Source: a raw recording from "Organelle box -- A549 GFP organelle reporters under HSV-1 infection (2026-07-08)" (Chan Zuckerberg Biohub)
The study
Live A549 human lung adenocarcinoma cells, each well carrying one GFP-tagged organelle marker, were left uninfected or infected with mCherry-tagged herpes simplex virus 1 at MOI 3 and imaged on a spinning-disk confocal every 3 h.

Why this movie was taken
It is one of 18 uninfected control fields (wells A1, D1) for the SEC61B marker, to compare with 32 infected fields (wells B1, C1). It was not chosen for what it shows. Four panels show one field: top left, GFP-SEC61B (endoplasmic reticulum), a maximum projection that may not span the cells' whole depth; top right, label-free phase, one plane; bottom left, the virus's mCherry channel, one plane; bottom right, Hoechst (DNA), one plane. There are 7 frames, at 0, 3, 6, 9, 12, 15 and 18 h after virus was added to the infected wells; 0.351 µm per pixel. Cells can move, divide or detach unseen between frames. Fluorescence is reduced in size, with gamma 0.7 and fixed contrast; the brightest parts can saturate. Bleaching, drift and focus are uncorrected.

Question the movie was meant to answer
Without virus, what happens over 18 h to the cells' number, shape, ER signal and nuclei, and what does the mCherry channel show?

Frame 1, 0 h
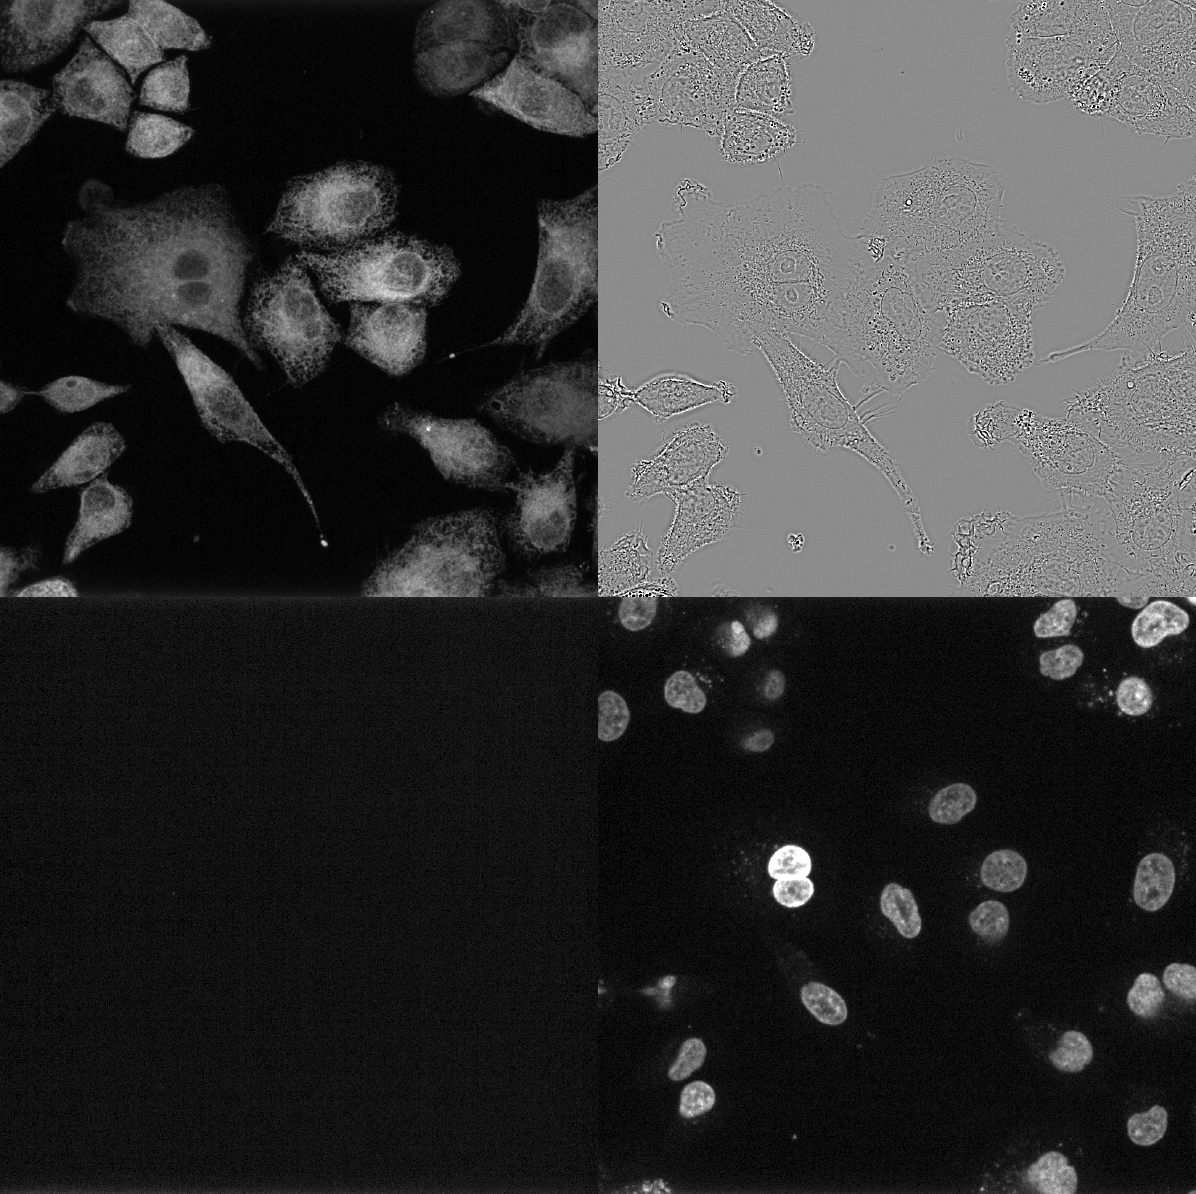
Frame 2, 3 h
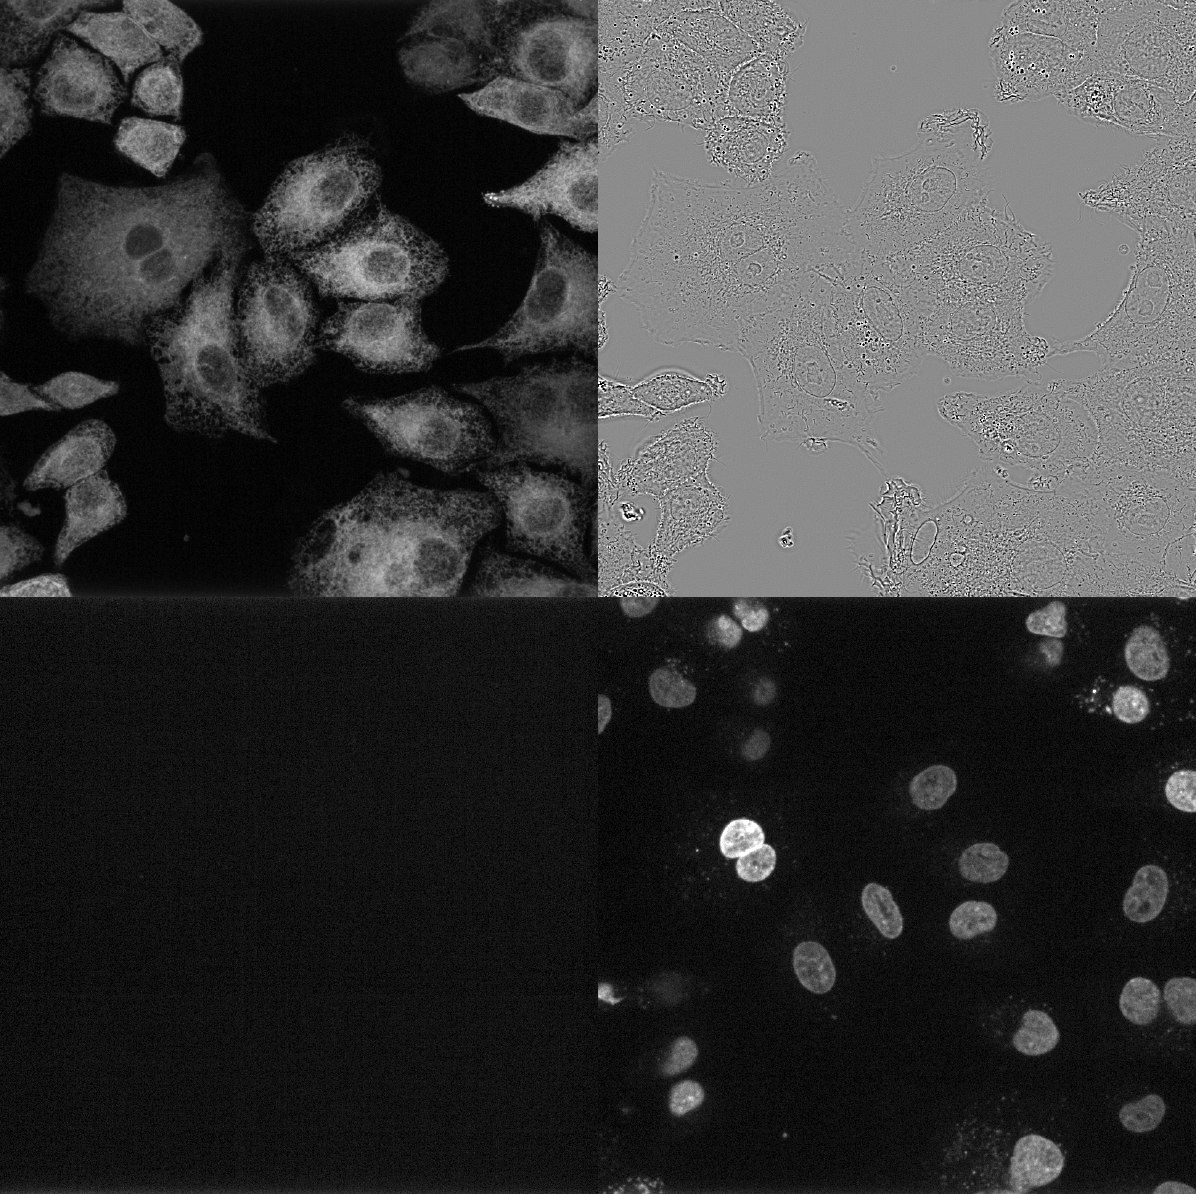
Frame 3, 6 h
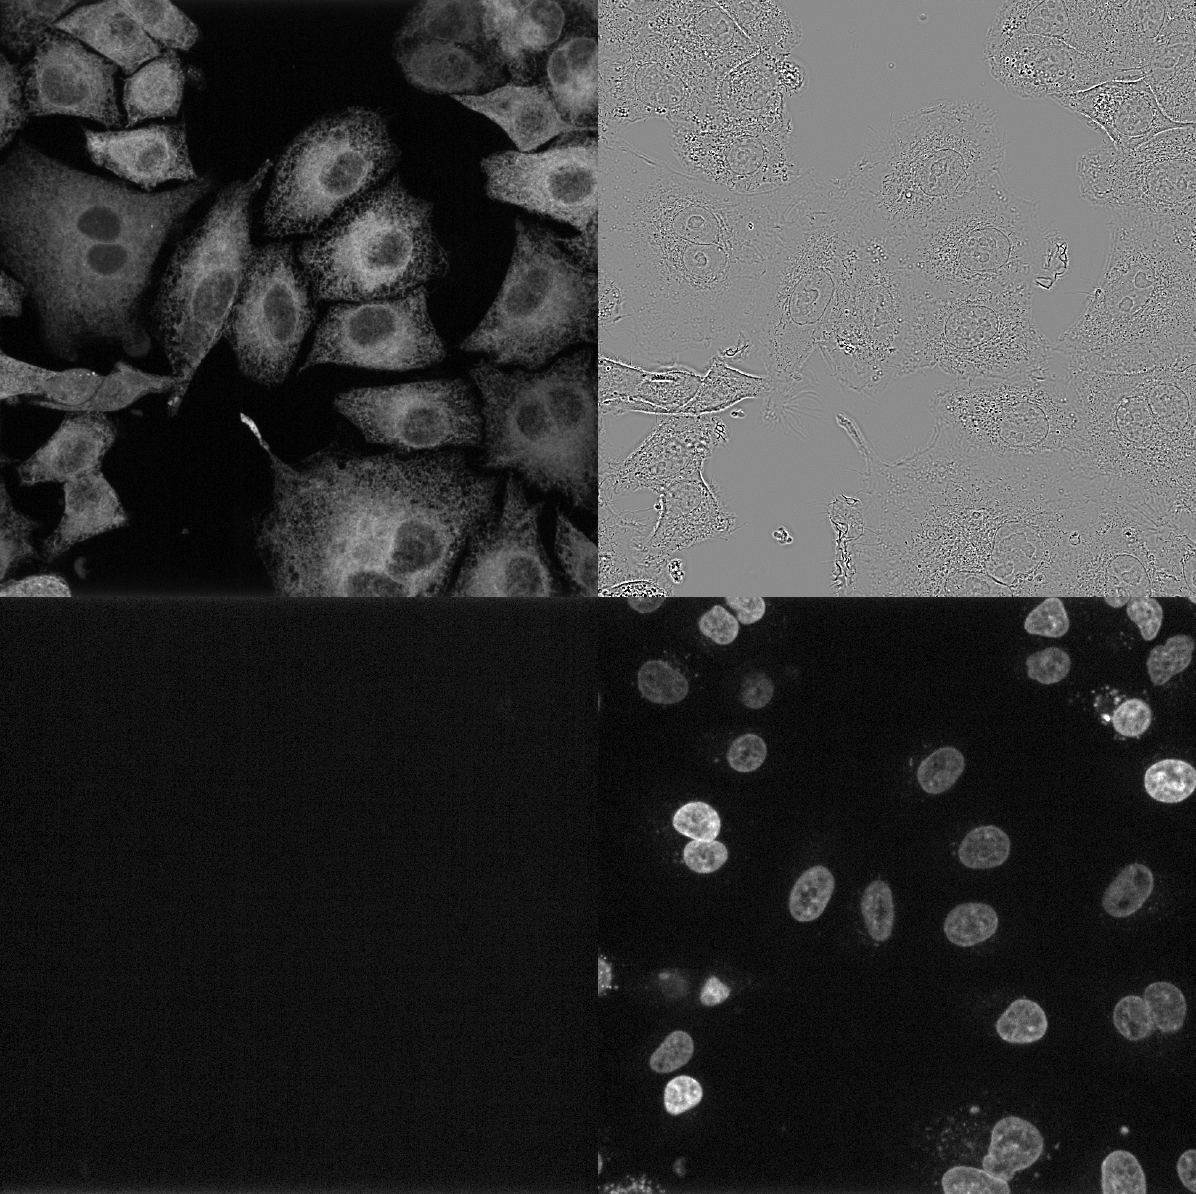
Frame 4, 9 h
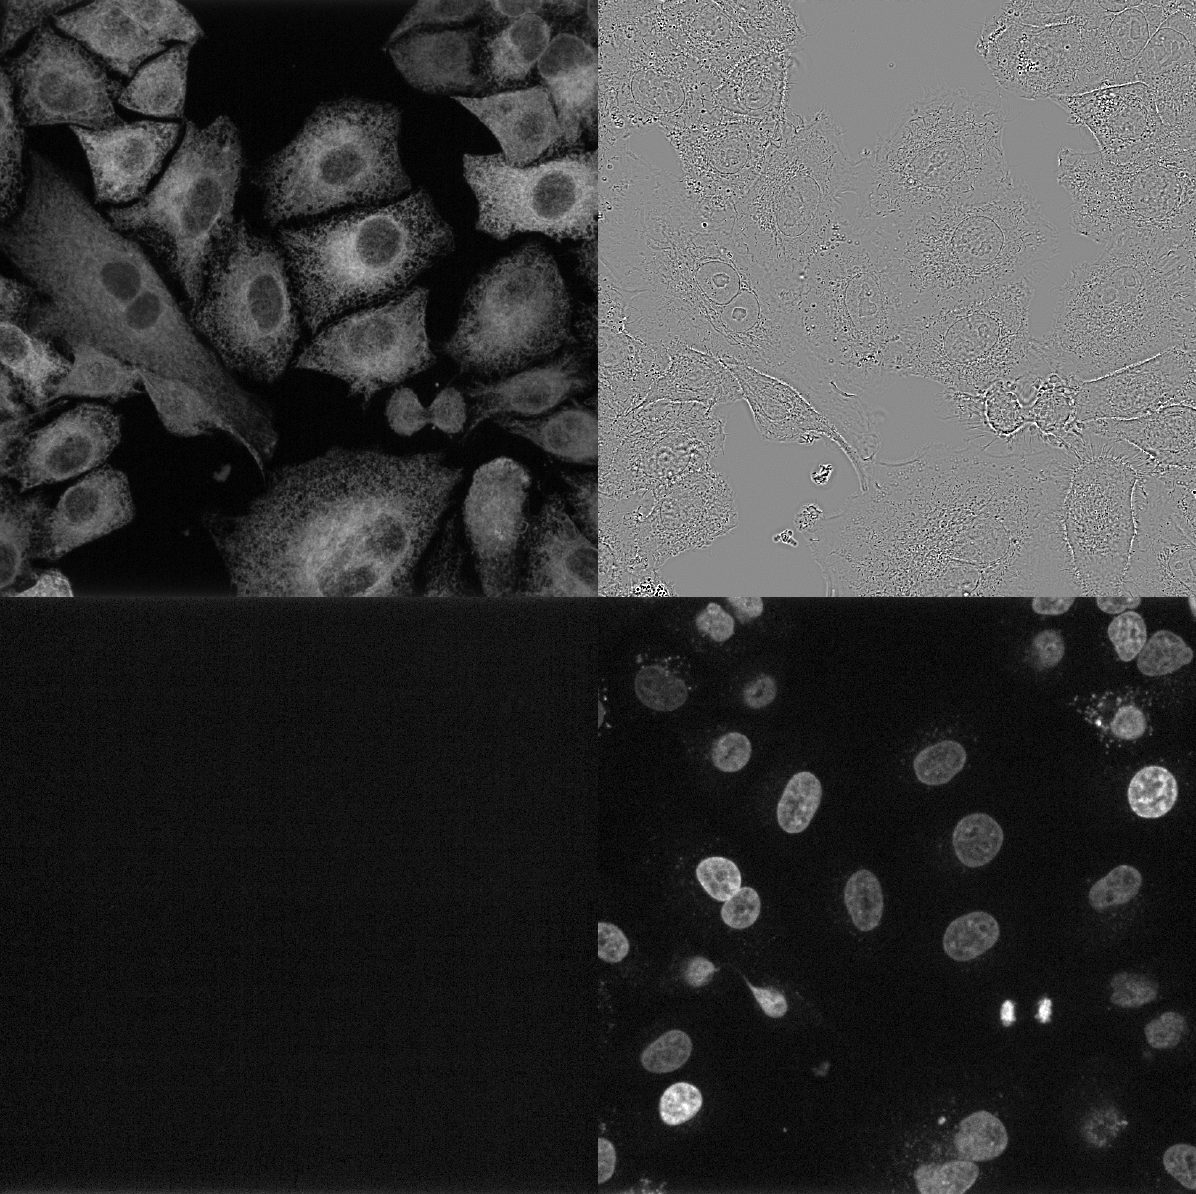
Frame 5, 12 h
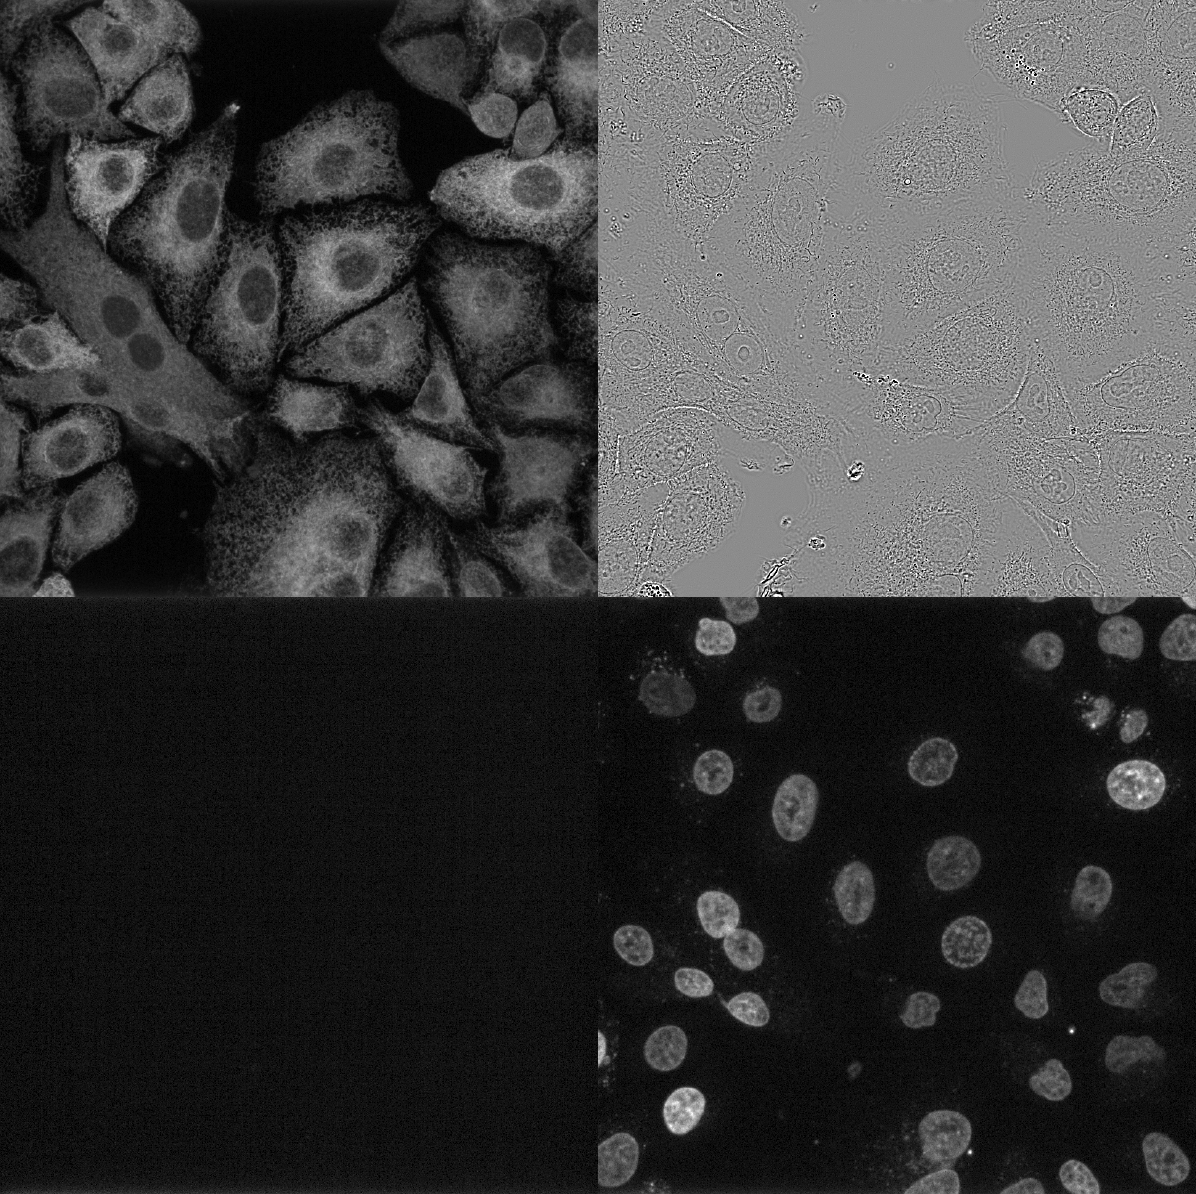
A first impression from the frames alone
A chromatin bridge between probable sisters appears to resolve by cell merging, with the nuclei rounding up again instead of dying. Seen: at 0 h a thin SEC61B-containing bridge with faint Hoechst joins two cells. At 9 h a Hoechst strand links a teardrop nucleus to its neighbour through a narrow neck. At 12 h the nuclei are closer and the neck is no longer distinct. At 15 h both nuclei lie in one arched ER territory, and at 18 h they are round and touching. Established: unresolved chromatin bridges can cause cleavage-furrow regression and binucleation (PMC8699595). Inference: these are the same two cells throughout, and the bridge persisted for many hours while the cells migrated before the furrow regressed. The return of a strongly deformed nucleus to a round shape would be the more unusual part. Tracking is weak between 0 and 6 h, and the 3 h interval could hide a cell swap or fusion of overlapping cells.

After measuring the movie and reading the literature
DNA-linked cell pair ends with nuclei touching
In one uninfected lung cancer cell pair, a thin DNA thread seen at 9 and 12 h was followed by the two nuclei drawing together until they touched at 18 h, but whether the two cells really became one could not be proved.

What is not shown comes first. Whether the two cells became one cannot be decided from this movie. There is no membrane marker, and the ER image is a maximum projection in which overlapping cells look continuous. I tested whether a dip in ER signal between nuclei marks a border. It does not: a border plainly visible at 6 h scores 0.85, nuclei of the pair against nuclei of other cells score 0.86-0.95 at 12 h, and at 15-18 h the nuclei are too close to score. Nor can the pair be traced securely from 0 to 9 h: the neck at 0 h holds no more Hoechst than cytoplasm, and at 6 h there is a clear border, no strand and a third cell alongside.

What is seen is one pair in one movie. Cells that fail to separate their DNA at division can stay tethered by a chromatin bridge. At 9 h a thin curved Hoechst strand, about 13 µm long, joins a small peak on one nucleus to the drawn-out tip of a teardrop neighbour. Its mean sits just under the 99.9th percentile of random paths, but its cross-profile is sharp. At 12 h it is shorter and far brighter, well beyond chance, so the first reader was wrong that it had gone. Hoechst is a single plane, so stacking did not create it. The nuclei then approach from about 27 to 11 µm and touch by 18 h, and the teardrop becomes oval. Their Hoechst brightness is the closest match in the field at 12 and 18 h, but unremarkable at 9 and 15 h and poor at 6 h, when one is out of focus. By eye, both lie in one arched ER territory at 15 h with no phase line between them.

Two sisters tied by a chromatin bridge at 9-12 h is likely (about 85%). Late furrow regression into a binucleate cell is the leading ending (about 50%), with separate sisters pressed together or overlapping close behind (35-40%). The cause of the bridge, and its fate, are untested.

No convincing strand was found in 0 of 5 other movies, with a search that misses faint or out-of-plane cases. This is a control well, so virus is not involved.

The biology is known. Live imaging showed binucleation 4.6-12 h after anaphase with strings to 21 h (PMC3343085); bridge lifetimes of about 10 h (PMC7347108) and tension-dependent nuclear deformation (PMC12528419) are also reported. The record has no paper. What remains is a single example in untreated A549 cells.

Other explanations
1. Bridge resolved, broke or slackened and two separate sisters lie pressed together or overlapping at 15-18 h: about 35-40%. For: crowding, no membrane marker, and the ER test cannot see borders under overlap. Against: one smooth arched ER territory and no transverse phase line at 15 h, judged by eye.
2. The 9 h bridge came from a new mitosis between 6 and 9 h, the 0 h neck being another, ordinary late-cytokinesis bridge: about 25-30% (origin only; compatible with either ending). For: 3 h gaps, no strand and a clear border at 6 h. Against: local count constant at three, in-plane Hoechst not reduced; single-plane intensity is weak evidence.
3. Fusion of unrelated neighbours, or cell-in-cell at 6 h where a rounded cell looks wrapped by another: about 5%. For: 6 h appearance. Against: DNA strand at 9 and 12 h.
4. Strand is an artefact of blur, noise or debris: below 5%. Hoechst is one plane, not a projection, so the strand is not made by stacking; it joins both nuclear tips in two frames.
5. Bridge caused by DNA dye and light: untested, possible; reported for SiR-Hoechst in the abstract of PMC10509460, a different dye.

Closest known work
Nearest: PMC3343085 (opened at passages): live H2B-GFP human mammary epithelial cells; persistent chromatin bridges ended in binucleation by furrow regression in 3 cells, 4.6-12.0 h after anaphase, and nuclear strings were still visible at 21.3 h. Same: bridge, long delay, late binucleate appearance. Different: telomere dysfunction, another cell type, finer timing, chromatin reporter. Left as new: only one example in an untreated A549 control, with weaker proof of merging.
PMC8699595 (opened at passages): review; bridges delay abscission for hours, then resolve, break or end in furrow regression.
PMC7347108 (opened at passages): bridge median lifetime about 10 h as cells migrate; passages read concern breakage.
PMC12528419 (opened at passages): intact bridges put nuclei under tension and elongate them; deformation is lower once bridges break. Explains teardrop to oval; passages read do not follow a nucleus through furrow regression.
PMC8505897 (opened at passages): many bridges break in mitosis, some last into interphase.
PMC10509460 (abstract only): SiR-Hoechst with light causes anaphase bridges.

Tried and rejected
ER dip between nuclei as proof of one cytoplasm: failed its control (visible 6 h border scored 0.85; separate overlapping cells 0.86-0.95 at 12 h; not scorable at 15-18 h). First strand detector missed the known 9 h bridge; a looser one was swamped by false hits; the stricter one found 9 h but not 12 h. Hoechst in the 0 h neck: not above cytoplasm. Integrated Hoechst as proof of sisterhood: rejected, one plane and nuclei flatten. A check over-split lobed nuclei at 15-18 h; the pair comparison was redone with a better split. Projection check: GFP is a maximum projection, so overlapping cells can look merged; this could produce the 'one ER territory' impression at 12-18 h.

